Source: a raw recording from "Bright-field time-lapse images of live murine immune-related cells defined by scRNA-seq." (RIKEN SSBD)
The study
Single live mouse cells were filmed in bright field, then isolated by an automated cell picker and profiled by single-cell RNA sequencing, which gave each cell its type. One set covers three cell lines (T cell, leukemia, hematopoietic progenitor); the other covers primary CD4+ T, CD8+ T and B cells.

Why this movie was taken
It is one of many recordings pairing a live cell's images with its sequencing-defined type; it was not chosen for any event. This cell was typed as T cell line; the lines were imaged as a mixture (inferred from the file name). No treatment or control is recorded; medium, temperature and substrate are unknown. Nikon Ti2-E, 20x, one focal plane, no fluorescent marker: grey levels are optical contrast and depend on focus. 30 frames, 1 min apart, 0 to 29 min. Field 32 x 32 µm, enlarged 4x (bicubic) to 0.08 µm per pixel, so fine detail is limited by the original 0.32 µm pixels. Contrast is fixed; no frames were dropped or averaged. The crop appears re-centred on the cell in each frame (inferred), so travel cannot be read.

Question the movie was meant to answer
What do the outline, size, surface and internal texture of this cell look like over 29 min, and do they change?

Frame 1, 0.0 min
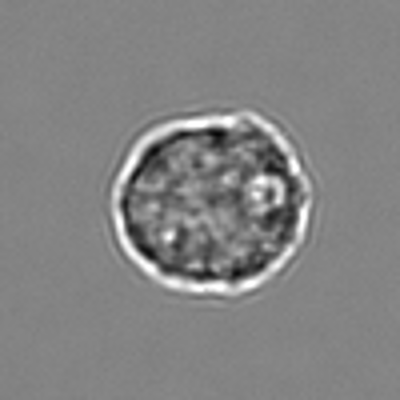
This is a single cultured mouse T-cell-line cell, a proliferating lymphoid cell in which a large nucleus normally fills much of the volume and leaves a modest shell of cytoplasm for mitochondria, endosomes, lysosomes and lipid droplets. Under the membrane, an actin-myosin cortex holds a free lymphocyte round against its internal pressure; when the cortex is locally remodelled, such cells can ruffle, bleb or polarise into a crawling shape. The recording asks how far outline and interior vary over half an hour in a cell whose identity comes from its own transcriptome.

At the start the cell is rounded and about 15 µm across, slightly longer than wide, which fits a large, growing line cell rather than a small resting lymphocyte. A continuous, sharp border suggests an intact membrane, and the cell is not polarised, with no leading edge or trailing uropod. The cortex is not perfectly even: the surface makes shallow corners on one flank, perhaps small ruffles or early protrusions. Near that flank sits a ring-like body about 3 µm wide, probably a vacuole or a cluster of vesicles or droplets. Smaller refractile granules are scattered elsewhere. No nuclear boundary can be picked out in this unlabelled focal plane, so cell-cycle stage remains open.

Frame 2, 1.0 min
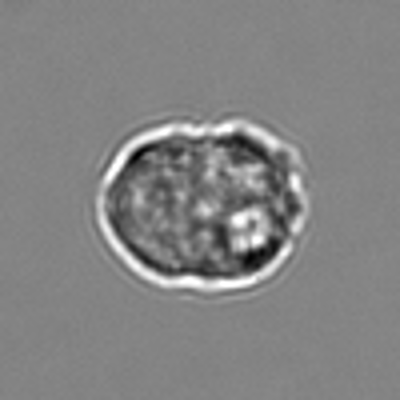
The cell has lengthened within a minute, from about 15.5 by 14.5 µm to roughly 16.5 by 13.5 µm, probably because its actin-myosin cortex is pulling unevenly. Shallow dents now face each other across the middle, as a partial band of contraction would produce. An early cleavage furrow could look similar, but no separating chromosomes can be made out and the dents are slight, so a passing squeeze is at least as likely. Rolling of an already oval cell could also contribute.

The end nearest the vesicle body has become scalloped, with small lobes pushing out while the opposite end stays smooth. This strengthens the earlier suggestion of ruffles or small blebs there, though it does not yet establish a front or rear. The vesicle body has shifted by almost 3 µm and now appears as several bright granules around a dark centre, favouring a cluster over a single vacuole. Cytoplasmic flow, motor transport or rotation could have moved it, and a focus change may alter its appearance.

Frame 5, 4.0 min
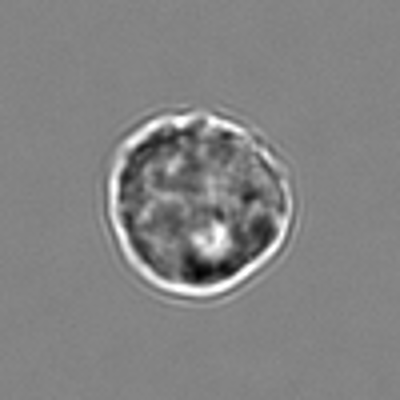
The cell's cortex is repeatedly remodelling, and its active patch has switched sides. By 2 min the paired dents were gone and the cell tapered toward the vesicle body. At 3 min that end was smooth, while the opposite flank carried a row of small, dark-centred lobes. By 4 min these had largely subsided and the cell was nearly round, about 15 µm across, with only small notches and a thin, uneven stretch of border. The vanished dents argue against a cleavage furrow.

The vesicle body stayed on its own side as the ruffled side switched, so in-plane rotation alone does not explain the change. Probably cortical tension relaxes locally, letting blebs or ruffles emerge, then actin and myosin pull them back; no lasting front forms. Similar projected area suggests redistribution rather than swelling.

The vesicle body was again a clean ring at 2 and 3 min, so my preference for a cluster was premature. Its later shift and blurring could reflect cell rolling.

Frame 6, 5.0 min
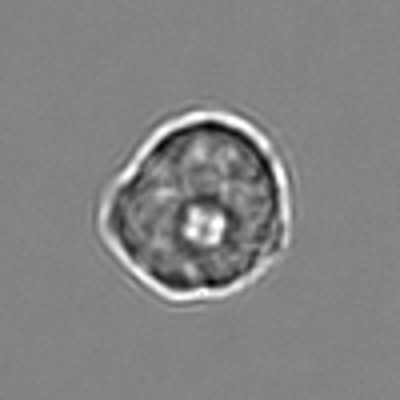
The cortex has moved its active site again, and the new bulge looks more like a bleb than a ruffle. The flank that was notched and thin-edged at 4 min is now smooth, while a broad, low swelling about 6 µm wide and 1 µm high has risen on another side. A faint dark arc continues beneath it along the line of the rounder cell body, as expected if membrane has been pushed off a cortex that stays behind; an out-of-focus fold could look similar. Across the cell, a second stretch of border is roughened, with a thin double edge. The cell still spans about 15 µm, so this remains local redistribution rather than swelling.

The vesicle body lies about 1 µm closer to the cell centre and resolves into roughly four bright granules around a darker middle. This tips me back toward a cluster of vesicles or droplets, although focus could break up a single ring. Its inward shift may be transport or rolling of the cell.

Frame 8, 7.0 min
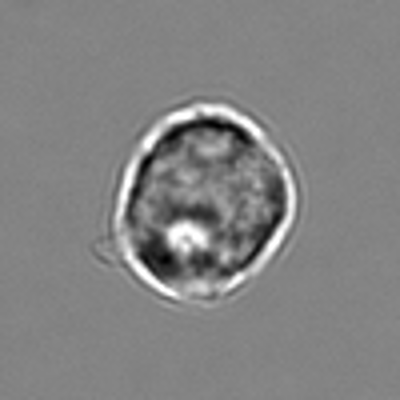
The cortex is still making and erasing protrusions within a minute or so, and the bleb reading gains support. The broad swelling seen at 5 min had flattened by 6 min, leaving a double edge higher on that flank. On the other side, a dark-centred lobe about 2 µm wide stood off behind a line continuing the cell body's contour, and a pointed corner rose farther along. By 7 min the lobe was gone and the corner blunted. In other cells, a bleb is drawn back over 1 to 2 min as a cortex reforms inside it and contracts [PMC4632591]; that probably happens here.

The cell is now an oval of about 16 by 14.5 µm, smooth except on the side nearest the vesicle body, where about 3 to 4 µm of border has turned pale and thin. This may be a new weak spot in the cortex, although the refractile body just inside could also dim the edge. A faint, thin-walled loop outside the border nearby may be a new, nearly empty bleb or membrane fold, though attached debris is possible.

The vesicle body has moved about 2 µm since 5 min, partly outward and partly around the cell centre, and looks like a horseshoe. This reverses its inward move, so rolling or cytoplasmic flow fits better than steady directed transport.

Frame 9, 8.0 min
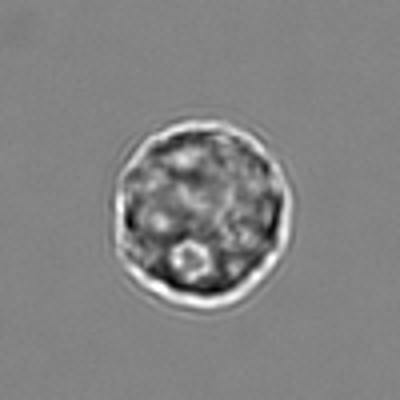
The cell has rounded up and its surface has gone quiet, as expected if cortical tension has evened out and pulled the protrusions back in. The 16 by 14.5 µm oval is now about 15 by 14 µm, with only shallow facets along the border and no distinct bleb; the pale stretch outside the vesicle body has become thick, continuous border again. The faint loop outside the membrane has gone, which favours a short-lived bleb or fold over attached debris, although debris could have detached or turned out of view. Projected area is only about 5% smaller, so rounding changed the cell's shape far more than its size. The border has thinned overall, so focus has changed too, and I would not infer water loss.

The vesicle body has moved about 1.5 µm closer to the membrane and is a complete, beaded ring again, with a darker centre. Its horseshoe form at 7 min was therefore probably a matter of tilt or height, not disassembly. Several granules are crisper and differently arranged, consistent with rolling or a change in height; cytoplasmic flow may also contribute.

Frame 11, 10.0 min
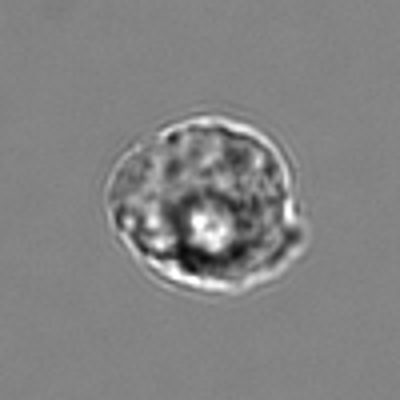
The cortex's quiet spell at 8 min was only a pause: the cell is blebbing again, now on two nearly opposite flanks. At 9 min the cell had a blunt corner on the side away from the vesicle body, and a thin-edged stretch of border lay between two small notches. A minute later the corner has smoothed away, while that thin-edged stretch has become a bulge about 8 µm wide, pale and granule-poor except at the end nearest the vesicle body. Across the cell, a dark-centred lobe stands off about 1 µm, with a faint line continuing the body contour beneath it. Both fit pressure pushing cytoplasm under membrane where the cortex has weakened or let go, though a ruffle seen at an angle could resemble the lobe. The border is also thinner over much of the cell than at any earlier minute, so a change of height or focus probably makes the bulge look weaker-edged than it is.

The vesicle body has moved about 2.5 µm since 8 min, mostly inward, and now appears as a compact bright mass with a tiny dark centre. Several granules have also appeared beside it, near the membrane. Rolling or a height change, perhaps with cytoplasmic flow, explains this more simply than vesicle fusion.

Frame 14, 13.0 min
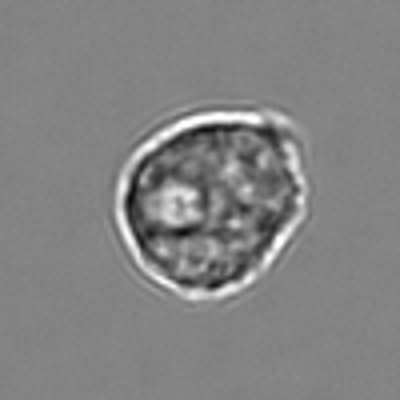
The cortex has gone through another round of blebbing, and retraction leaves a visible trace. By 11 min the dark-centred lobe of 10 min was gone, while the large thin-edged bulge had probably sunk into a low, pale stretch of border with bright beads along it, carried part-way round the cell in the same sense as the vesicle body. Such crumpling is expected when a cortex reforms under a bleb and draws in its slack membrane; in a mechanical model, membrane wrinkles if the cortex shrinks faster than the membrane does [PMC4632591]. By 12 min that stretch was smooth.

Meanwhile a smooth cap about 7 µm wide had risen elsewhere at 11 min, over a dark line continuing the cell body's contour. At 12 min a row of small bright beads lay on roughly the same side, which may be the cap collapsing. The vesicle body and the texture around it had turned by about 50° in between, however, so cap and beads overlap only partly, and a cluster of tiny new blebs could look similar.

By 13 min the beaded border and a faint corner lobe lie farther round the cell. The vesicle body has swung about 70° around the cell centre in the same rotational sense, so this last step may be mostly the cell turning rather than a new active site. The vesicle body keeps its tiny dark centre, supporting one persistent structure; its paler, broader look probably reflects height. The cell still spans about 15 µm, without lasting polarity.

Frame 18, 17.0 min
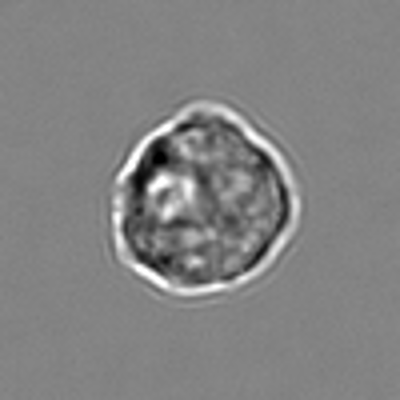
The T cell's cortex completes another bleb cycle, repeating the order of bulge, beads and smooth border that followed the bulge of 10 min, this time with little turning to confuse it. The flank away from the vesicle body swells into a broad cap at 15 min, crumples into a pale, beaded patch outside a dark inner contour at 16 min, and is smooth by 17 min. This order fits actin and myosin drawing slack membrane back in, though neither protein is labelled. Beading can also arise without a bulge being caught: at 14 min it appears along the vesicle body's own side, perhaps as tiny blebs. The vesicle body stays on that side, so in-plane turning cannot explain these switches.

At 17 min a new cap about 5 µm wide rises over a dark line, and the border beside the vesicle body is again thin and rough. The cell still spans about 15 µm.

The vesicle body goes from a compact ring to separate granules to an open horseshoe. That could be a loose cluster seen at changing tilt or focus, but granules this small sit near the optical limit, so a lobed vacuole remains possible. It may surround the centrosome, where T cells often gather vesicles, but nothing here marks that.

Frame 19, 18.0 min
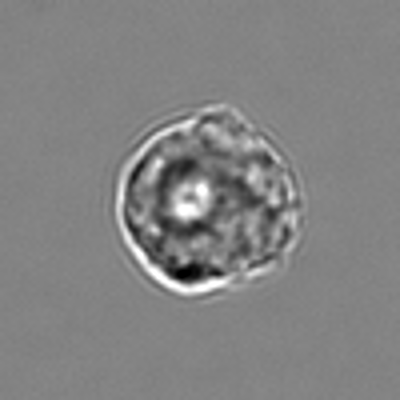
The T cell's cortical activity has swung to the flank away from the vesicle body, where it now covers nearly half the circumference, broader than the caps described so far. That border was smooth at 17 min. It is now thin, doubled and broken by small notches, while the rough stretch beside the vesicle body has smoothed. The 5 µm cap has shrunk to a narrow, thin-edged corner at one end of the disturbed arc. Probably the cap is being drawn in while many small blebs or folds form along the arc. The cell still spans about 15 µm, but a tilt that puts this flank at a different height could exaggerate the difference.

The vesicle body has moved about 1.5 µm toward the cell centre and closed from a horseshoe into a compact ring with two bright granules. This recovery again supports one persistent cluster seen at changing tilt. The surrounding granules are also rearranged, so rolling probably contributes to both changes, perhaps with cytoplasmic flow.

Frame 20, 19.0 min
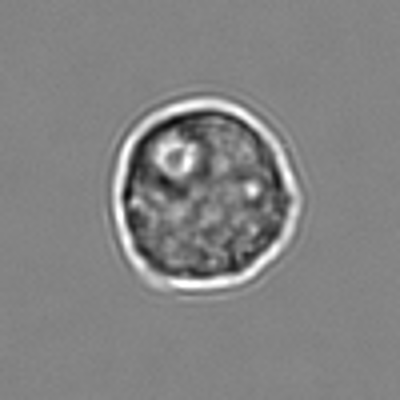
The T cell's cortex has pulled its surface nearly smooth, ending the broadest disturbance so far within a minute, with no beaded collapse caught on the way. The thin, notched arc is now an even border, leaving one small blunt corner about where a notch was, probably a last fold or bleb remnant. A short, blurred stretch on the opposite flank may be a shallow bulge just forming. The cell still spans about 15 µm, but its outline encloses about a tenth more area than a minute ago, too quick for growth and probably a change of height or flattening. There is again no lasting polarity.

The border has thickened almost all round, including where it was already smooth, so cell height or focus has changed too. Some of the half-circumference activity I described at 18 min may therefore have been the cell's tilt rather than extra blebbing.

The vesicle body has moved about 3 µm, from near the centre to near the membrane, and is a wider ring with a clear middle. The surrounding granules have also changed, so rolling probably contributes, perhaps with cytoplasmic flow.

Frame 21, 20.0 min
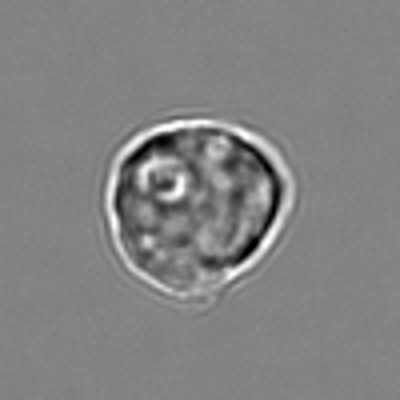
The T cell's cortex has given way again on the flank away from the vesicle body, ending the smooth interval within a minute. A pale, granule-poor swelling about 6 µm wide now sits there, with a thin-walled lobe and a small notch at one edge. A dark line continues the cell body's contour partway beneath it, as expected if pressure has pushed membrane off the cortex. The swelling includes or adjoins the blurred stretch seen at 19 min, so that was probably its beginning. The blunt corner persists as a broader taper, so it was not simply a last remnant being retracted. The cell still spans about 15 µm.

The vesicle body has moved a little over 1 µm, turning about 20° around the cell centre, while its ring has opened into two bright arcs around a dark middle. Other granules have changed markedly, so in-plane turning alone does not fit. Internal flow or a change in tilt or focus is more likely.

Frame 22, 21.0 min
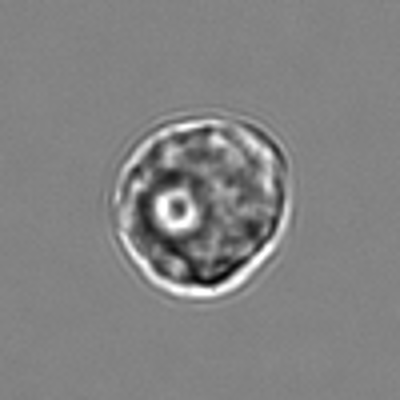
The T cell's cortex has pulled in the pale swelling and its thin-walled lobe within a minute, while membrane appears to lift on another flank. Smooth, thick border now covers the former swelling, but a dark line still cuts off a small pale pocket about 3 µm wide beneath it, perhaps granule-poor cytoplasm not yet drawn back. The blunt taper has rounded off. Beside it, about 6 µm of border is thin and dim outside a bright, beaded inner line, which fits a low new bleb or crumpled membrane, though tilt could produce a similar double edge. Near the vesicle body, a short stretch of border is also faint and broken. The cell is rounder and slightly smaller, about 14 µm across, more likely from rounding or a height change than volume loss.

The vesicle body has moved about 2.5 µm, ending closer to the centre, and its two arcs have closed into a compact ring, again favouring one persistent structure. The inward component means in-plane turning alone cannot explain the move; rolling or cytoplasmic flow probably contributes.

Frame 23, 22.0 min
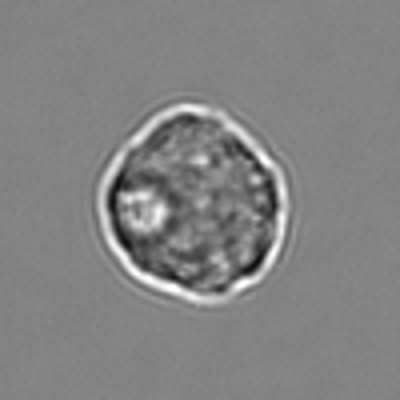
The T cell's cortex has again drawn in or smoothed over its local protrusions, but the cell now settles into a faceted, slightly tapered shape rather than a sphere. The thin, doubled border and the faint stretch beside the vesicle body have both become continuous, thick border, and the pale pocket is gone. Flattened sides meeting at blunt corners, with a small notch at the end opposite the taper, suggest uneven cortical tension. A few granules lie just inside the formerly doubled flank, so part of the beaded inner line at 21 min may have been granules rather than crumpled membrane.

The cell spans about 15 by 16 µm, up from 14, too large a rebound to credit to growth in a minute. Flattening or a change of height is likelier, and the thicker border shows that focus has changed too.

The vesicle body has moved about 2 µm outward to lie against the membrane, and its compact ring has become a mottled ring of granules. This again fits a cluster moved by rolling or cytoplasmic flow.

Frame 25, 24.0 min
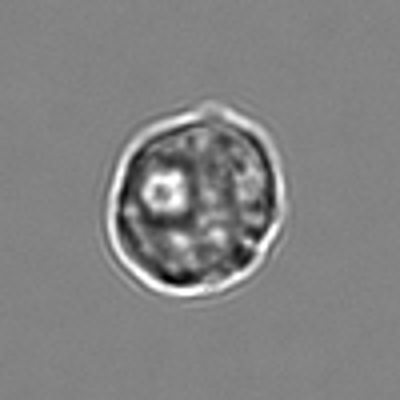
The T cell's cortex has gone through another bulge and retraction, ending with a small protrusion elsewhere. At 23 min the faceted cell had stretched into an oblique oval, with a thin-edged bulge about 6 µm wide on the flank away from the vesicle body. Granules lay inside it, unlike the pale swelling at 20 min, so cytoplasm with organelles had probably flowed in under a weakened cortex; tilt could thin that border too. By 24 min the flank is rounded and thick-edged again. A pale peak about 2 µm wide now breaks the border nearby, over a dark line continuing the body contour, which fits a tiny bleb or gathered membrane fold. The cell spans about 14 to 15 µm.

The vesicle body swung about 30° around the cell centre and inward by 23 min, then about 50° back the other way by 24 min, 2 to 3 µm each time. On the return the surrounding texture matches best at nearly the same turn, so part of this swing is probably the whole cell rocking in place; the match is weak, so tumbling or cytoplasmic flow contributes as well. The body is now a crisp ring of roughly five lobes around a dark centre, again supporting one persistent structure, although sharper focus contributes.

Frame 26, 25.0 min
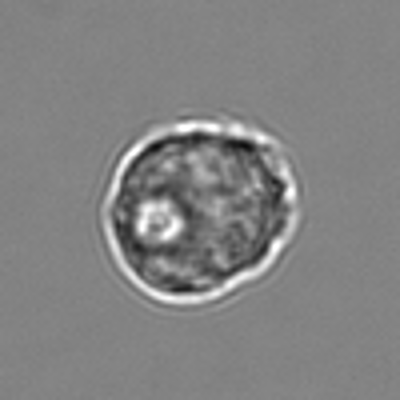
The T cell's cortex has opened another broad active zone, spreading from near the small peak seen at 24 min around the side away from the vesicle body. The peak has gone, and roughly 12 µm of previously smooth border is now broken into bright beads. At one end, a pale pocket about 3 µm long lies outside a dark inner line. This fits membrane lifting off the cortex while neighbouring stretches crumple as actin and myosin draw them in, but no full bulge was caught, so a row of tiny new blebs is equally possible. A shallow dent lies beyond this zone, and the cell's long axis has swung toward it, still only about 15 to 16 µm.

The vesicle body has moved about 2 µm, swinging some 35° back around the cell centre and slightly outward, and keeps its lobed ring though one side is fainter. The rest of the interior matches best at a similar turn, so the cell has probably rocked back in place. Turning cannot explain the newly beaded border, since no stretch so beaded was there to be carried round. The other granules have lost contrast, so height or focus has probably changed too.

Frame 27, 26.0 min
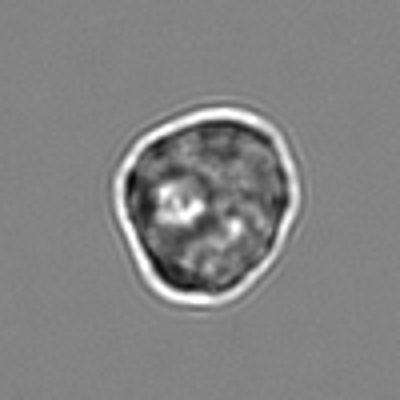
The T cell's cortex has drawn its broad active zone back in within a minute, leaving a taut, faceted cell much like the one at 22 min. The beaded border and pale pocket are now continuous, smooth membrane, and the dent beyond them has flattened into a straight side. No larger bulge followed the beads, which leans toward membrane already being gathered in, though tiny short-lived blebs would leave the same result. Two flattened flanks converge on a narrower, blunt end, probably where cortical tension is uneven. With no ruffle or extended front there, this is not evidence of crawling polarity. The cell spans about 15 by 16 µm, and its border is thicker all round, so a height or focus change may hide some remaining folds.

The vesicle body has moved about 1.5 µm, mostly inward, and its lobed ring has become a lopsided cluster, open on one side. A separate bright granule now stands out across the cell centre. Rolling or cytoplasmic flow could bring it into focus, so I would not call it a piece shed from the cluster.

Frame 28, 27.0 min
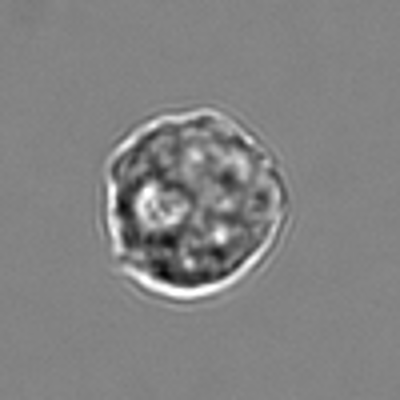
The T cell's cortex has let go again on two sides, ending the smooth interval at 26 min. On the flank away from the vesicle body, the border is thin and beaded and leads into a low, dark-centred swelling about 4 to 5 µm long, as expected if a weakened cortex lets cytoplasm push outward while neighbouring membrane crumples. Beside the vesicle body, a small notch breaks the border next to a pale pocket, perhaps a tiny bleb or fold. The blunt end stays smooth and thick-edged, so the activity is local, although a tilt with the focus change could thin the other borders. The cell spans about 14 to 15 µm.

The interior has barely turned this time: the vesicle body has moved only about 0.5 µm, and the bright granule noted at 26 min keeps nearly its place. Rolling therefore explains little of the new border activity. The vesicle body has closed from a lopsided cluster into an oval ring with granules inside, again favouring one persistent cluster, with sharper focus contributing.

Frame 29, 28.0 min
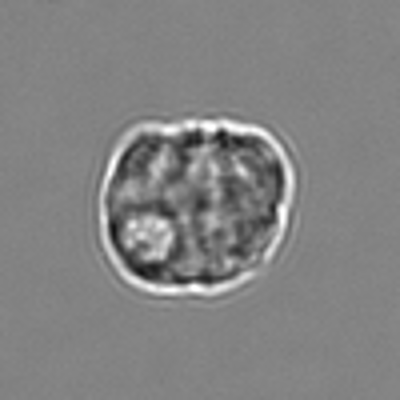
The T cell's cortex has drawn in both active sites from 27 min and now pinches slightly across the cell's middle. The beaded flank and its dark-centred swelling have become thick, rounded border, and the notch beside the vesicle body is gone. One side is flattened and finely scalloped, with a small notch almost directly opposite, much like the paired dents at 1 min. Uneven actin-myosin tension probably explains this better than a cleavage furrow: the dents are shallow, the earlier pair vanished, and no separating chromosomes can be made out. A short stretch of border away from the vesicle body is faint and broken, perhaps a new weak spot or just tilt. The cell spans about 15.5 by 14 µm, so this is again a change of shape rather than size.

The vesicle body has moved about 2.5 µm, outward and around the cell centre, and its ring has filled into a compact mass of granules, further supporting a cluster. The separate bright granule can no longer be identified, so rolling, flow or a height change has resumed after last minute's pause.

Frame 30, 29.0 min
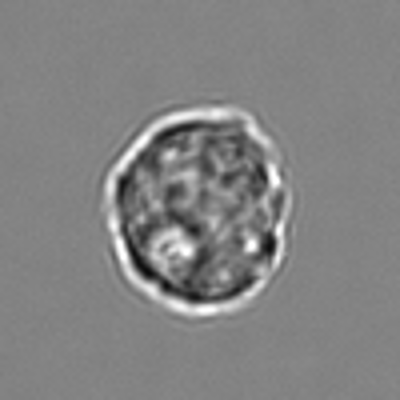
The T cell's cortex has released the squeeze across its middle, and the cell has lengthened along a new axis, about 70° from that of a minute ago, to about 14 by 16 µm. Both dents have gone, further weakening the cleavage-furrow reading. The vesicle body has turned only about 20 to 25° around the cell centre, so in-plane turning alone does not explain the new axis; reshaping or a tumble must contribute. On the flank away from the vesicle body, a blunt corner leads into thin, broken border, and a dark-centred pocket about 2 to 3 µm long lies outside an inner line, probably a low bleb or fold over the cortex.

The vesicle body has moved about 2 µm, partly inward, opening into bright arcs around small dark centres. It looks slightly wider than at the start, about 3.8 µm in the last ten minutes against 3.2 µm in the first ten. Slow swelling or more vesicles joining could do this, but so could a gradual change of height. A bright granule now stands near the active flank, but I cannot link it to the one at 26 to 27 min.

Over 29 min, the cell repeatedly remodels its outline while staying near 15 µm across, with no visible division, lasting polarity or loss of border integrity.

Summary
This T-line cell probably balances internal pressure against a contractile actin-myosin cortex. Where the cortex weakens or detaches, membrane appears to lift as a low bleb; a cortex reforming beneath would then pull it back, which in other cells takes 1 to 2 min [PMC4632591]. The cell began as a slightly faceted oval (0 min), briefly showed paired dents (1 min), then raised lobes and bulges on changing flanks (3 to 7 min). It was nearly smooth at 8 min and blebbing again by 10 min. Two bulges gave way to beaded, then smooth border (10 to 12 and 15 to 17 min), the best evidence for retraction. Broad disturbance at 18 min gave way to a smooth border at 19 min, followed by further cycles (20 to 27 min), a second slight pinch (28 min) and a new low pocket (29 min). A ring-like body, probably a vesicle or droplet cluster, persisted while shifting up to about 3 µm per minute, through turning and rocking of the cell (11 to 12 and 23 to 25 min), tumbling and perhaps cytoplasmic flow. No division, crawling front or obvious loss of membrane integrity appeared.

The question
The movie answers this partly. The cell's outline clearly changes: a rounded body about 14 to 16.5 µm across alternates between smooth (8, 19 min), peaked (24 min) and notched or pocketed (29 min); projected area varies by about a tenth either side of its mean, with no lasting trend. Its surface bears lobes, bulges and beads, mostly gone within one or two minutes. How much of the outline is active is less certain: the border is thinnest overall in the broadly disturbed frames (10, 18, 27 min) and thickest in the smooth ones (19, 26 min), so height or focus exaggerates the contrast. The interior is granular and, apart from the ring-like body, matches itself poorly from one minute to the next, whereas two smoother cells of the same line keep their pattern. Rolling, flow and focus cannot be separated here. One focal plane gives neither volume nor nuclear state, and one cell cannot show what typifies the T-cell line.

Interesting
1. The ring-like body survives repeated cortical remodelling and looks wider with time, from about 3.2 µm in the first ten minutes to 3.8 µm in the last ten. It could be lysosomes, endosomes or lipid droplets around the centrosome, or a multilobed vacuole; its granules are near the optical limit. I am fairly confident it is one persistent structure, but unsure of its identity and of the widening, which a height change could mimic. LysoTracker, a lipid dye and a centrosome marker, imaged in 3D, would distinguish these.

2. Thin or broken border is somewhat commoner opposite that body (about 35% of that third of the outline, as at 3, 15, 18 and 27 min) than beside it (about 23%, as at 1, 7 and 14 min). This might reflect hidden cortical polarity. Confidence is low: the difference is small, a fixed optical bias could produce it, and tilt could thin the far border. Mapping bleb angles against the body in many cells, with labelled cortex and centrosome, would test it.

3. Blebbing persists without polarisation. Of three other T-line cells in the set, two stay round, one with a single small attached protrusion, and the third is rough-edged and carries a deep waist for about ten minutes, unlike the one-minute dents here. Blebbing could therefore mark a state such as a cell-cycle stage, poor adhesion, or handling stress. The cycling is moderately certain, its cause unknown. Actin, myosin and membrane reporters, myosin inhibition, adhesive substrates and viability dyes, filmed every few seconds, would separate these possibilities.

